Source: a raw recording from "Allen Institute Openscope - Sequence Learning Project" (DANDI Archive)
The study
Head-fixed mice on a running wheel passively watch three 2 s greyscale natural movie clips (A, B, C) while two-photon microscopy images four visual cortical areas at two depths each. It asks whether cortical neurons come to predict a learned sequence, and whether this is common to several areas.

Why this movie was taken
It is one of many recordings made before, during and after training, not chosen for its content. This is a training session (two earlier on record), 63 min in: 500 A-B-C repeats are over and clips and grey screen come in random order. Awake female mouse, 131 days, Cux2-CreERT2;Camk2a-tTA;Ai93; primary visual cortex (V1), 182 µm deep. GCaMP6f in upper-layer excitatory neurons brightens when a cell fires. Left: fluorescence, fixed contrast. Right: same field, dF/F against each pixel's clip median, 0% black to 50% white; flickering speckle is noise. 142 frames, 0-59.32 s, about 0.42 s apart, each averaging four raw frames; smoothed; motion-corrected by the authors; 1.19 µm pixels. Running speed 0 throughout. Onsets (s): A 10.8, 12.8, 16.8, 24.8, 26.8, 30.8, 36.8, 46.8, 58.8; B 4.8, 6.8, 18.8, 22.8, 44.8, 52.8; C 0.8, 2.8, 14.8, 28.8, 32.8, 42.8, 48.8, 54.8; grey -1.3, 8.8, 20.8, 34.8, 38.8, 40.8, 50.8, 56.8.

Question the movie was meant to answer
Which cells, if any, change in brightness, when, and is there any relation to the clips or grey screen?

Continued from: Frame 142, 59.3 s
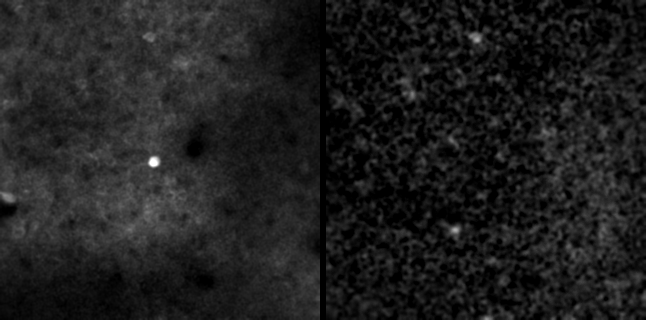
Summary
Excitatory neurons in layer 2/3 of V1 combine visual drive with local and internal signals. Spikes admit calcium, which brightens GCaMP6f until calcium is cleared, so bursts outlast the spikes. Here a few neurons fired at a time, mostly for about a second or less, while the rest stayed near baseline. In B, an upper soma fired first and a ring-shaped neighbour followed about 0.4 s later (5.9/6.3, 19.8/20.2, 24.0/24.4, 45.9/46.3 and 53.9/54.3 s). Other cells returned at preferred moments of B, C and A, less reliably. Grey lowered tissue fluorescence by about 6% relative to the clips and cut the number of active sites to less than half, but did not abolish firing: strong bursts came in grey at 34.9-36.6 and 51.7-53.0 s. Diffuse dF/F, probably mostly neuropil, also recovered during prolonged grey at 42.1 s and was low early in C at 55.1 s, so state or input history adds to the visual drive.

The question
Many somata brighten briefly, and some are related to the clips. The mid-B pair is convincing: the leader fires in five of six showings, peaking about 1.0-1.2 s after onset, and the follower in all six at 1.4-1.6 s, weakly in the one from 6.8 s, which immediately repeated B. The relay followed C, A and grey alike, so it does not require the learned order. A compact spot above the steadily bright cell, probably a dendrite, and a lower soma each light late in B (1.5-1.9 s) in four of six showings. Less certain are an upper soma active 0.9-1.4 s into C in seven of eight showings, and a soma near the top edge active 0.5-0.9 s into A in seven of nine; several of those responses are weak, and the A cell also bursts at other times. Shuffling the clip labels rarely or never matches the B cells (p < 0.001), and matches the C and A cells in under 1% of shuffles before allowing for the many cells tested. Somata are fewest in grey. One lower neuron fired soon after grey replaced C in all three sampled cases and in none of four other greys; this could be an offset response, a sign of the missing A, or chance. In typical population imaging only a minority of one- and two-spike events are detected [PMC8060029], and saturated dF/F hides differences in size, so weak tuning and any effect of expectation remain unresolved.

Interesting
1. Diffuse fluorescence falls within about half a second of most grey onsets, and the same grey-related drop appears in two other recordings of this mouse. Tissue sharpness does not change with it, so focus is an unlikely cause; lost visual drive to neuropil is likely (moderate confidence), since V1 neuropil responds to images more reliably than somata [PMC5519560]. The recovery in grey at 42.1 s and the drop at 55.1 s need something more, such as arousal or network state. Pupil tracking and local field recording would test that.

2. Three adjacent neurons fire together at 28.2 s, 1.4 s into A. The strongest also fired 1.3 s into A at 26.1 s, and another at 12.2 and 38.3 s, 1.4-1.5 s into A, yet most A showings leave them quiet. Common input or local connections are possible. I am confident of the co-activation, less so of its A link. Extracted traces over hundreds of A showings, corrected for neuropil, would test it; paired recording would test connectivity.

3. The brightest cell stays steadily bright with a filled centre and never exceeds about 4% dF/F. Its indicator has probably entered the nucleus, perhaps through overexpression or poor health (moderate confidence; a silent cell is possible). A z-stack, repeat imaging and targeted electrical recording would show whether it still fires normally.

